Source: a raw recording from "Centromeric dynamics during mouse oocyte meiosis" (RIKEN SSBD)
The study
A collection of confocal time-lapses of mouse oocytes in meiosis, made to follow SUMO, PIAS ligases, Sgo2 and PP2A at centromeres, and centromeric cohesion. PIAS1 is a SUMO ligase; PIAS1(dn) is its dominant-negative C350S form.

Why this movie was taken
It is one of several recordings of oocytes expressing mNeonGreen-PIAS1(dn). Others in the set express mNeonGreen-CENP-C, probably as a comparison, though the record does not say so. Green is the PIAS1(dn) fusion; magenta is H2B-mCherry, marking chromosomes. There is one fluorescence panel and no transmitted light. Each of the 45 frames is a maximum projection of 10 planes 2.7 µm apart, so depth is lost and objects at different heights can overlap. Frames are about 20.1 min apart, from 0 to 882.5 min; the meiotic stage at time 0 is not recorded. The field is 30 µm wide (0.068 µm per pixel). Whole-field jumps are probably the microscope re-centring on the chromosomes. Images are smoothed, gamma 0.8, with fixed contrast per channel for this movie alone; a weak channel may show mostly background. Bleaching is uncorrected. No treatment times are given.

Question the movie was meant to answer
In an oocyte expressing PIAS1(dn), where is the fusion over time, and how do the chromosomes change in arrangement and position, if at all?

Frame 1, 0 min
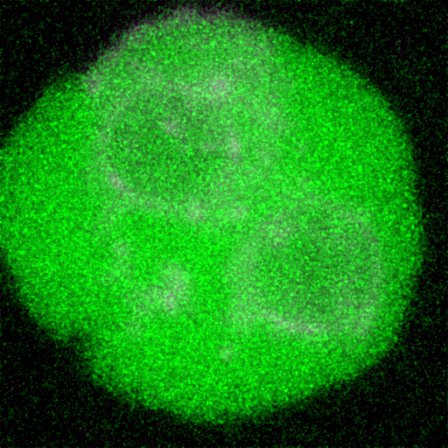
This is the nucleus, or germinal vesicle, of a mouse oocyte still in prophase I. The oocyte itself is about 80 µm across in general, so this rounded, roughly 28 µm body can only be its nucleus, and the dark surroundings are cytoplasm. PIAS1(dn) fills the nucleoplasm and is scarce outside, so the nuclear envelope is still holding it in. Two rounded regions, each about 10 µm wide, contain less of the fusion and are probably nucleolus-like bodies. H2B-mCherry marks faint chromatin along their rims and in scattered patches, so the bivalents have not yet condensed into separate bodies. PIAS1(dn) shows no clear centromeric foci, although a bright nucleoplasm in projection could hide them.

Normally, resumption of meiosis breaks down the envelope, chromosomes condense, and a spindle aligns the bivalents. Separase then cleaves arm cohesin at anaphase I, while Sgo2-PP2A protects centromeric cohesin so that sister chromatids stay paired until meiosis II. PIAS1 promotes SUMO attachment to target proteins. The C350S form presumably lacks ligase activity and may compete with endogenous PIAS1. The experiment can therefore show where this protein goes once the nucleus opens, and whether chromosomes still condense, congress and separate; the lobed nuclear outline alone does not establish that breakdown has begun.

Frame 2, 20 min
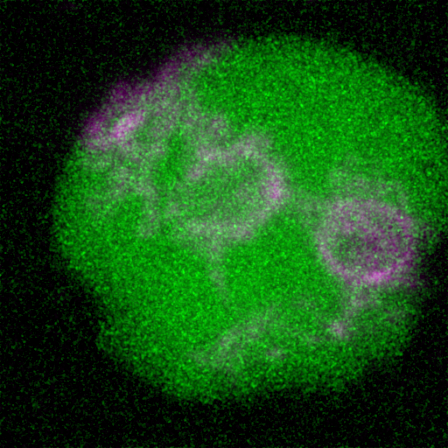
The nucleus is still closed at 20 min: PIAS1(dn) fills the nucleoplasm up to a sharp boundary, and the cytoplasm remains dark, so bulk envelope breakdown has not happened. The fusion is dimmer, but without a matching rise outside. Bleaching or a shift in the imaged depth could explain this, and slow leakage diluted into the much larger cytoplasm cannot be excluded.

Chromatin stands out more clearly. H2B-mCherry now outlines two rings, each about 6-7 µm wide, with strands leading away and a dense patch against the nuclear edge. This fits chromatin wrapped around nucleolus-like bodies and tethered to the envelope, probably with early condensation beginning. The rings are smaller than the regions seen at 0 min, so the bodies may be shrinking as meiosis resumes, but nuclear rotation or a different optical depth could produce the same change. Separate bivalents are not yet visible, and PIAS1(dn) still forms no distinct centromeric foci.

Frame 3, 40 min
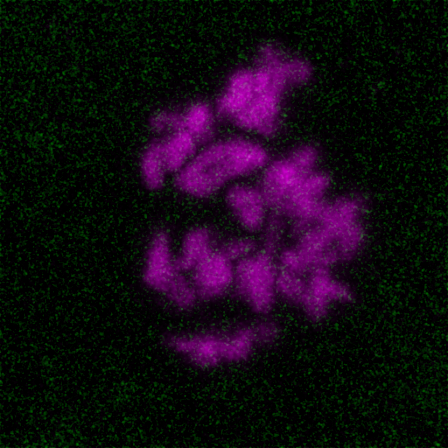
The nuclear envelope has broken down within this 20 min interval, releasing PIAS1(dn) into the cytoplasm. The sharp nuclear boundary is gone, and the fusion falls to a faint, nearly uniform speckle. Spreading from a roughly 28 µm nucleus through a typical 80 µm oocyte would dilute it about 20-fold, so mixing alone could explain most of the loss; degradation is not needed, though not excluded. PIAS1(dn) shows no foci on chromosomes, so any centromere-bound pool is below detection here.

The chromatin has condensed into thick, bright bodies, many 2-3 µm wide, probably bivalents singly or in overlapping groups. One elongated body has a paler centre, as a bivalent looped around its chiasmata might, though overlap could mimic this. Both chromatin rings have gone, consistent with nucleolus-like bodies disassembling. The chromosomes lie scattered over roughly 15 by 22 µm without a plate, as expected before a spindle has gathered them. PIAS1(dn) expression has therefore not prevented envelope breakdown or condensation.

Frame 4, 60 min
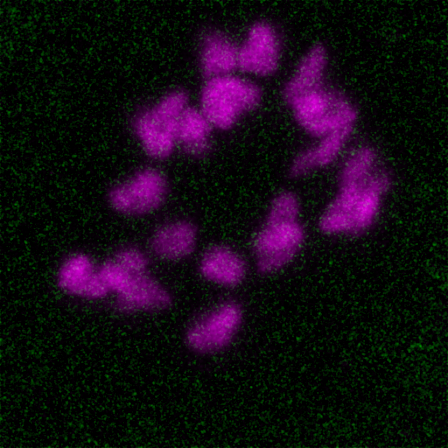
The bivalents have moved apart and outward, leaving a chromatin-free centre roughly 6-8 µm across within an irregular ring. Their overall spread has grown from about 15 by 22 µm to about 22 by 22 µm. Because a hollow shell of chromosomes would probably project some over its centre, this gap favours a ring or belt seen roughly end-on, unless the stack missed the top or bottom. In other mouse oocytes, microtubules assembling after envelope breakdown push chromosome arms outward, producing a prometaphase belt around the early spindle. The same process is probably acting here, although microtubules are unlabelled.

The chromosomes also look more compact, with several isolated bodies about 2.5-3.5 µm long. About a dozen bodies or clusters can be separated, so some must hold more than one of the 20 bivalents expected in mouse. No plate has formed. PIAS1(dn) remains faint and diffuse, without detectable centromeric foci, and its expression has not prevented this early rearrangement.

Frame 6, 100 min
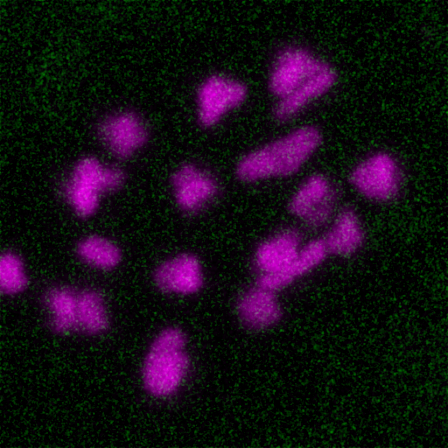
The bivalents are still dispersing and individualising in early prometaphase, with no plate yet. Most of the spreading occurred by 80 min, when the set grew from about 22 µm to at least 27 µm in its longest direction. One bivalent now sits at the field edge, so others could lie beyond it. About 16-19 bodies can be separated, close to the 20 bivalents expected, although overlap prevents an exact count. One is about 6 µm long and could be a stretched bivalent or two end to end.

The open centre persisted at 80 min, but by 100 min several bodies project into it. This weakens the earlier end-on belt reading: the belt may have tilted, or bivalents may be moving inward. Growing microtubules probably drive these movements, with kinetochore attachments too immature to align the chromosomes. In other mouse oocytes congression takes hours, so this is not evidence of a delay. PIAS1(dn) remains faint and diffuse, without centromeric foci.

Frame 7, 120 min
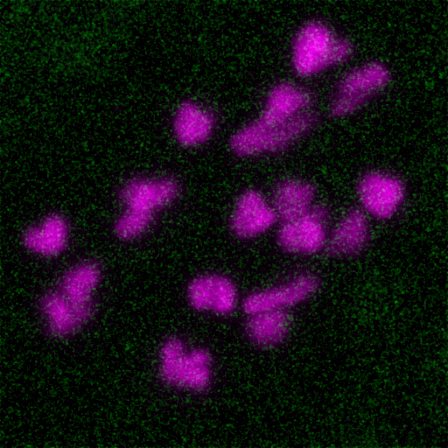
The bivalents are still rearranging in prometaphase, without forming a plate. Those on one flank have shifted about 4 µm toward the others, while several on the opposite flank have moved less than 1.5 µm. This uneven movement rules out a simple whole-field shift, though drift or rotation of the set could contribute. The overall spread remains about 25-26 µm, so the bivalents are changing places more than gathering. The bivalent cut off at 100 min is now fully in view, and about 16-19 bodies are distinguishable.

Microtubules are probably pushing arms and pulling on early, unstable kinetochore attachments. Three elongated bodies, about 4-6 µm long, lie at similar tilts and could be bivalents stretched along a developing spindle axis. Overlap could mimic this, and the spindle is unlabelled, so bipolar attachment remains a guess. The bivalent near the middle supports loss of the open centre. PIAS1(dn) stays faint and diffuse, with no detectable centromeric foci.

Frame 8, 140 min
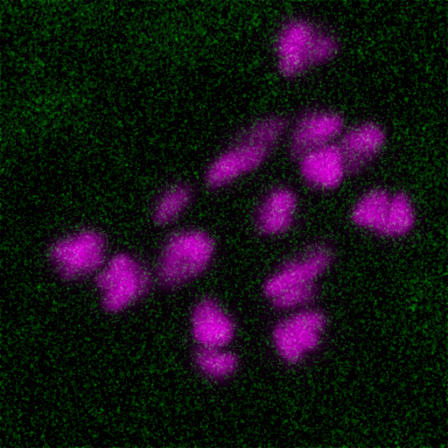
The bivalents are still moving individually in prometaphase, but more of them now share an orientation, as expected if a spindle axis is emerging. About six to eight bodies tilt the same way, compared with three at 120 min, and one is about 6 µm long. Bivalents probably take up this tilt as microtubules pull homologous kinetochores toward opposite poles while chiasmata hold them together. This strengthens the earlier guess of a common axis, although several bodies do not conform and overlapping pairs could look stretched.

Gathering is slight. The set still spans about 24-25 µm, mainly because one body or pair lies apart at the periphery; the others fit within about 18 µm along that direction. Only about 14-16 bodies are separable, probably because more overlap, and there is no plate. Movements of several micrometres in 20 min make some identities uncertain. PIAS1(dn) remains faint and diffuse, without detectable centromeric foci.

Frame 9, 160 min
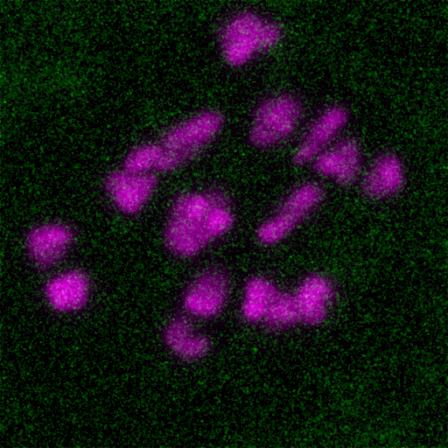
Some bivalents are probably now under clear tension in prometaphase, though the set has not begun to gather into a plate. Three slender bodies, about 5-6 µm long and only 1.5-2.5 µm wide, lie almost parallel. One of them narrows between two thicker ends, as expected if homologous kinetochores are pulled apart while chiasmata hold the homologs together. It may be the compact bivalent near the middle at 140 min, now stretched, or a neighbour that moved in. The shared tilt matches that seen earlier and strengthens the case for a spindle axis, although the spindle is unlabelled.

The bivalents still span about 23-25 µm, and the two on one flank now sit farther from the rest, so attachments are probably still being made and lost. About 16-18 bodies can be separated; a broad central mass probably contains two or three overlapping bivalents.

PIAS1(dn) remains diffuse, without detectable centromeric foci, but its cytoplasmic signal has climbed at every time point since 60 min to about twice its level then. Continued synthesis of the fusion would probably explain this, since bleaching would lower it.

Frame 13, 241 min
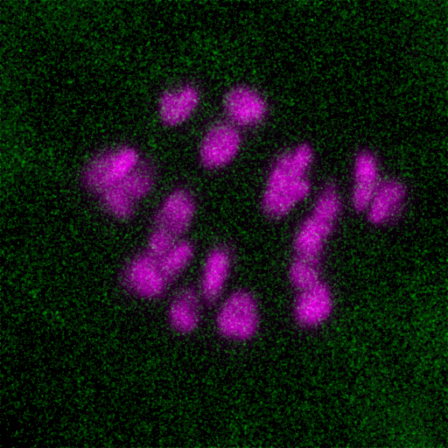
The bivalents have begun to gather in late prometaphase, though they have not formed a plate. Their spread falls from about 25 by 23 µm at 160 min to 22 by 17 µm; most of this comes by about 220 min and continues mainly along one direction. The outlying bivalents rejoin the group, probably because kinetochore attachments and motor forces are drawing them toward the spindle equator.

The shared tilt of elongated bivalents has become steeper by roughly 20-30°, so the presumed spindle axis may have turned. The span shrinks most nearly along that axis, as congression predicts. A gap about 5 µm wide now separates groups on two flanks, which could be a belt viewed obliquely, although uneven congression fits too. Some bodies remain rounded, either because they are viewed end-on or because they are not under tension.

PIAS1(dn) stays diffuse without centromeric foci. It is slightly stronger away from the chromosomes, perhaps because the spindle region excludes it, but uneven background could explain this.

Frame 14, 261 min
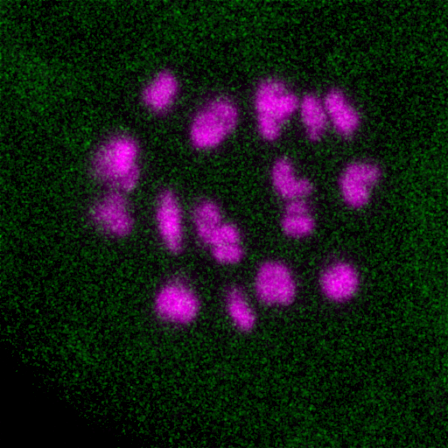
The bivalents are reshuffling within prometaphase and have not formed a plate. Their spread becomes rounder, going from about 22 by 17 µm to 19 by 18 µm, and roughly 16-18 bodies are separable. Several elongated bivalents now tilt opposite to the lean shared at 241 min, by some 30-50°, so the presumed spindle axis has probably turned, though others do not conform. Most bivalents circle a few inner ones, and the longest single bodies have shortened from about 5-6 to 4-4.5 µm. A belt tipping toward end-on view would explain both, but loss of tension could also shorten them. The narrowing runs mainly across the new tilt, so it is not clear evidence of congression.

The oocyte edge is probably now in view, about 8 µm from the nearest bivalent. Migration toward the cortex or rotation of the whole oocyte could bring it there. PIAS1(dn)'s channel drops to black beyond this edge, so the diffuse speckle comes from the cytoplasm, though autofluorescence may contribute. No centromeric foci appear.

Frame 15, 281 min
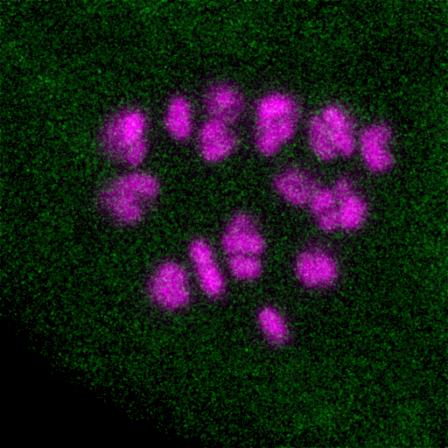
The bivalents are still changing places in prometaphase, with no net gathering. Their spread stays near 19-20 by 18 µm, most remain around a chromatin-free gap, and about 16-18 bodies can be separated. Those on one flank move about 1-2 µm one way and those opposite move the other way, but bivalents nearest the oocyte edge do not complete the circuit. The set has therefore not simply turned as a rigid ring. Individual microtubule attachments are probably still being made and corrected, although identities are uncertain where bivalents overlap.

One slender bivalent, about 4.3 µm long, narrows between two thicker ends and keeps the tilt seen at 261 min. It is probably under tension, so a general loss of tension is less likely. Only a few others share its tilt, leaving the spindle axis uncertain.

The nearest bivalent is now about 6.5 µm from the oocyte edge, down from 8 µm. This fits slow migration toward the cortex, but oocyte rotation or a changed imaging depth could also explain it. PIAS1(dn) remains diffuse, without centromeric foci.

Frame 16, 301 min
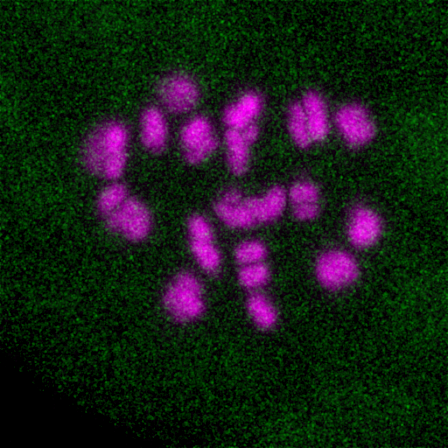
Most of the outer bivalents have turned around the set in one direction by about 7-13°, while the inner ones have moved independently. The slender bivalent thought to be under tension shifts about 1.7 µm inward without changing tilt, and a few others move against the turn. A rotating spindle carrying most bivalents, with individual attachments still being corrected, would explain both.

There is still no plate, and the spread is unchanged at about 20 by 18 µm. At least one bivalent has moved into the former central gap, where a curved body about 5 µm long is probably two overlapping. With overlaps loosened, about 17-20 bodies can be separated. Six to eight elongated or two-lobed ones are now roughly parallel, more than at 281 min, so a common spindle axis is again plausible.

The nearest bivalent is back to nearly 8 µm from the oocyte edge, so the approach at 281 min was not sustained migration. PIAS1(dn) remains diffuse, without centromeric foci.

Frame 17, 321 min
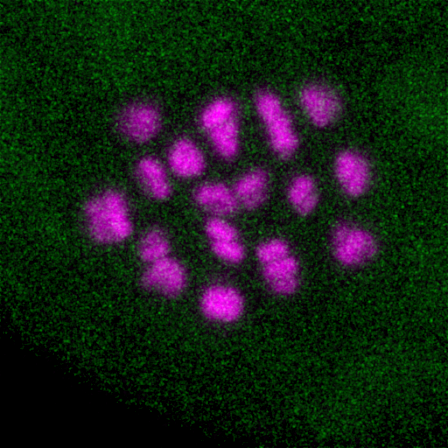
The chromosome set turns much further, so the rotation seen at 301 min is now clearer and extends to inner bivalents. Most bivalents move around the centre in one direction by about 12-30°. At least two slender ones, including the inner one thought to be under tension, change tilt by a similar 15-20°. Position and orientation turning together suggests that a spindle is carrying most bivalents, although it is unlabelled. The nearby oocyte edge keeps its direction, so in-plane rotation of the whole oocyte is less likely.

The turn is not rigid: one inner bivalent hardly moves, and the curved central body now resolves into two, supporting overlap. About six elongated or two-lobed bodies remain roughly parallel, strengthening the case for a shared spindle axis. One pair gives way to a slender body about 4.7 µm long, either a newly stretched bivalent or overlapping ones.

The spread remains about 20 by 16-17 µm, without a plate. PIAS1(dn) remains diffuse, without detectable centromeric foci.

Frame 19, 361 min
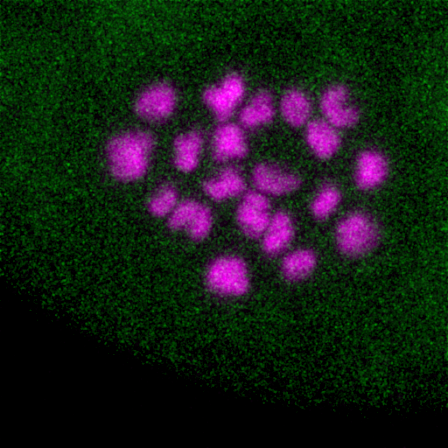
The bivalents have swung back against the 301-321 min turn, and overlapping ones have separated. Most outer bivalents move about 5-15° around the centre in the reverse sense, mainly by 341 min, while several inner, elongated ones change tilt by roughly 30-50° in that same reversed sense. A spindle that rocks and tips partly out of the imaging plane would explain both, with the tilt changing more than the positions, but individual reattachment could contribute.

About 20 bodies are now distinguishable, matching the 20 bivalents expected and giving no sign that homologs have separated. The slender body seen at 321 min is probably replaced by two compact ones, favouring overlap over tension there. Few bodies exceed about 3.5 µm, so bivalents are probably less stretched or seen more end-on. With the set spanning about 19 by 15 µm, no edge-on plate is visible, although a plate seen face-on could look scattered.

The nearest bivalent is about 6 µm from the oocyte edge, but this distance has fluctuated before. PIAS1(dn) remains diffuse, without centromeric foci.

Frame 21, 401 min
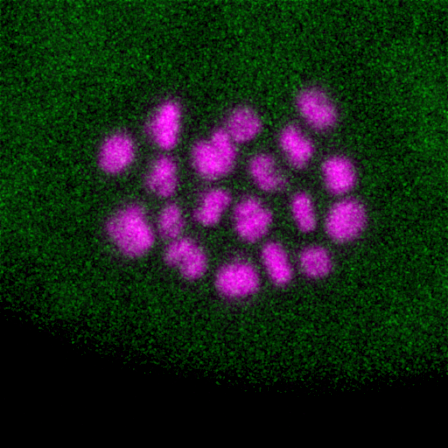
The bivalents reverse again, turning sharply in the 301-321 min sense and then partly swinging back while spacing out more evenly. By 381 min, outer bivalents have moved about 18-36° around the centre; by 401 min one flank has reversed by up to about 20°, while the opposite flank barely moves back. A rocking or tilting spindle, with attachments still adjusting, would explain this uneven turn. The oocyte edge changes direction by about 8° in the sense of the larger turn, so rotation of the whole oocyte may contribute, but is too small to explain it all.

About 19-20 bodies are separable, one probably overlapping another, and none looks like separated homologs. They span about 18 by 14-15 µm, slightly less than before, and fill the interior. Most are compact, at 2.5-3.5 µm, as bivalents pulled nearly along the line of sight would look. A broad, tilted or face-on plate is therefore plausible, but the projection cannot distinguish it from scattered bivalents. PIAS1(dn) remains diffuse, without centromeric foci.

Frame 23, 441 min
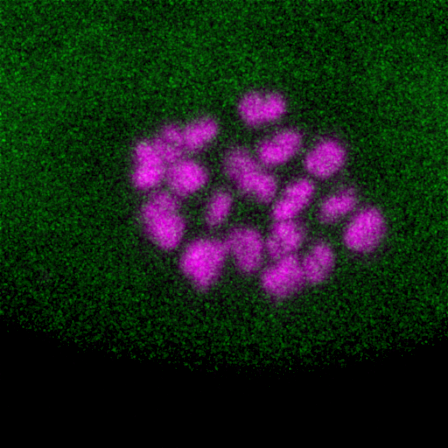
Most bivalents turn around the set again, by about 15-40° in the sense of the 361-381 min turn, continuing through 421 min. Two or three on one flank shift by only about 5°. The oocyte edge turns the same way by about 6°, so whole-oocyte rotation could contribute only part of this. Some elongated bivalents change tilt by roughly 50-90°, opposite to the sense of the turn. A spindle pointing nearly along the line of sight would do this when it tips slightly in depth, though attachments may also be adjusting.

Six to eight bivalents now share a broad tilt, and the set is slightly shorter along it, about 13-14 µm against 17 µm across. Even the elongated ones are no longer than about 3.7 µm, compared with 5-6 µm at 160 min, so a plate seen obliquely or nearly face-on remains possible. On the opposite flank several bivalents now touch or overlap; about 17-20 bodies remain, without evidence of homolog separation.

The nearest bivalent is about 4.5-5 µm from the oocyte edge, the closest so far, consistent with slow cortical migration or a depth change. PIAS1(dn) stays diffuse, without centromeric foci.

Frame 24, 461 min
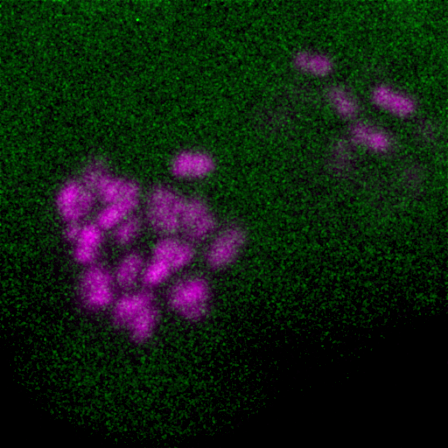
The oocyte has probably entered anaphase I between 441 and 461 min, about seven hours after envelope breakdown, with separase opening arm cohesion so that homologs part. In other mouse oocytes this comes about eight hours after breakdown (PMC12436617). Chromosomes that formed one set now form two, their centres about 17 µm apart. The separation roughly follows the tilt shared by bivalents at 441 min, so that tilt probably did mark the spindle axis.

The set nearer the cortex has about 16-18 separable bodies and carries roughly half of the H2B-mCherry signal the whole set had at 441 min, as expected if each homolog pair has split. The other shows four clear, slender bodies plus several faint blurs, probably partly outside the imaged depth, so equal segregation of individual chromosomes cannot be judged. The near set is about 12 µm both along and across the separation direction instead of forming a band, so the spindle probably tilts in depth. A plate before anaphase could then have been seen obliquely or face-on, and its absence cannot be inferred.

The cortex bulges around the near set, probably as the first polar body begins to form; no closed furrow is visible. PIAS1(dn) shows no centromeric or midzone enrichment, and its expression has not blocked this separation.

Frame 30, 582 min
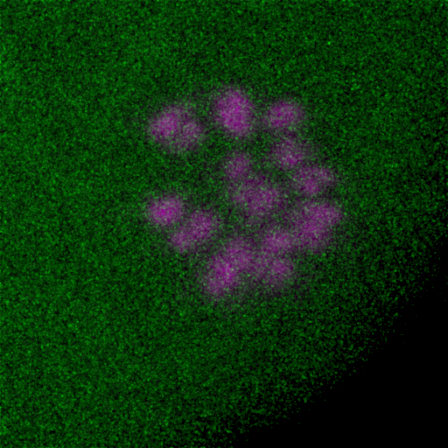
The oocyte has probably finished meiosis I and reached prometaphase or metaphase II. The remaining chromosomes gathered into a dense clump by 501 min, about 10 by 6 µm, as expected in telophase I. The clump holds just under half of the pre-anaphase H2B-mCherry signal, as one homolog set should. This is probably the oocyte's retained set: cytoplasm surrounded it and no cortex was nearby. Chromatin just beyond the oocyte edge at 542 min may be the polar body's set, supporting anaphase I at 461 min, although no closing furrow was seen.

By 542 min the clump had opened into a band about 17 µm long, with two chromosomes left off it, probably as a new spindle formed. Within another 20 min the chromosomes spread over about 16 by 23 µm; now about 15-18 bodies span 13 by 14 µm. A ring or belt of prometaphase II chromosomes, seen edge-on and then turned toward face-on, would look like this, so the band need not have been a plate that failed. Poor alignment is also possible. The count does not show sister separation. H2B-mCherry dimmed abruptly, suggesting greater depth rather than bleaching alone. PIAS1(dn) remains diffuse, without centromeric foci.

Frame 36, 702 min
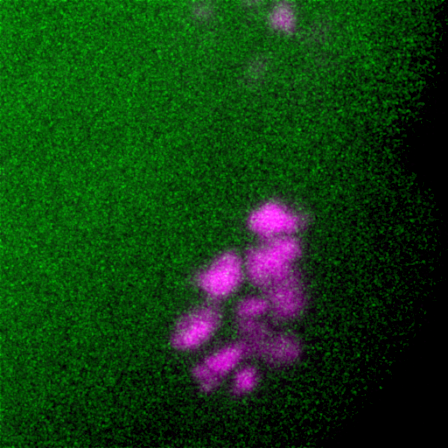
The view has moved from the oocyte's set to a second chromosome set, probably the polar body's, so these brighter chromosomes are not a brightened version of those at 582 min. The oocyte's set drew into a band about 15 by 10 µm at 602 min, then loosened into about 16-18 bodies by 622 min. That fits a prometaphase II spindle tipping or still aligning its chromosomes. The second set appeared beside the cortex while the first remained largely intact, so it was not produced by the first dividing. It has stayed near the field's centre since 642 min.

This set holds about 10-12 separable bodies or clusters across 13 by 9 µm, and barely rearranges from 662 to 702 min, as expected if it lacks an active spindle. A notch in the cell outline fits a polar-body boundary, but cytoplasmic signal still joins the sets in projection, so complete cytokinesis is unproven. PIAS1(dn) is fainter around this set, perhaps because the cytoplasm is thinner there, and forms no centromeric foci.

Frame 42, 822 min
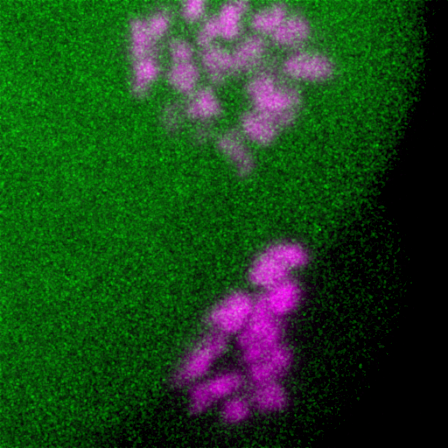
The oocyte probably holds its chromosomes in a metaphase II-like state, while the polar body beside it stays nearly inactive. The oocyte's set comes back into view from 742 min, nearly disappears at 782 min and returns by 802 min, probably through changing depth or tilt. At 802 min about 17-20 bodies span roughly 13 by 11 µm. They regroup by 822 min without forming two sets, so nothing suggests sister separation. In other mouse oocytes, cytostatic factor maintains this arrest. A face-on plate or persistent misalignment could explain the scatter, and the projection cannot separate them.

The polar body's set keeps its overall pattern, but bodies on one flank close into a nearly continuous mass, through clustering or rotation into overlap. From 702 to 822 min the PIAS1(dn) signal in the polar body falls by about half while the oocyte's rises slightly, and by 802-822 min a clear step marks the boundary between them. Two cytoplasms no longer mixing, with new fusion made mainly in the oocyte, would probably explain this, although less overlap in projection could also darken the polar body. Closed cytokinesis therefore remains unproven. No centromeric foci appear on either set; a small bright particle at 722-782 min lies in the cytoplasm, away from the chromosomes.

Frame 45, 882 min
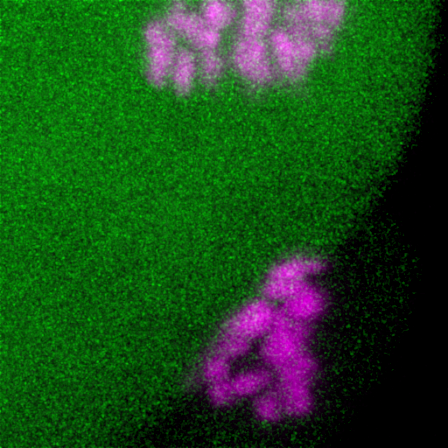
The oocyte's chromosomes have probably pulled into a more ordered metaphase II-like row, or their spindle has tipped in depth. The loosest chromosomes, nearest the polar body, leave view in steps: one straggler remains at 842 min, two faint, blurred ones lie beyond the main margin at 862 min, and the margin is nearly even by 882 min. Several elongated bodies now lie roughly parallel across a front about 13 µm wide. The gap between the sets widens from about 4.5 to 10-11 µm, while the polar body's set shifts only about 1.5 µm, so field movement cannot explain it. But the gap was also about 11 µm at 782 min before closing again, so stragglers may be dropping out of the imaged depth instead of joining a plate. The set is cut off by the field edge, so a full plate, or sister separation beyond it, cannot be judged.

The polar body's chromosomes keep their pattern but pack slightly tighter, their set shortening by about 1.5 µm, as expected without an active spindle; rotation could also shorten it.

PIAS1(dn) never formed visible centromeric foci after envelope breakdown, and expressing it did not prevent the apparent first division. Its effect on alignment remains open.

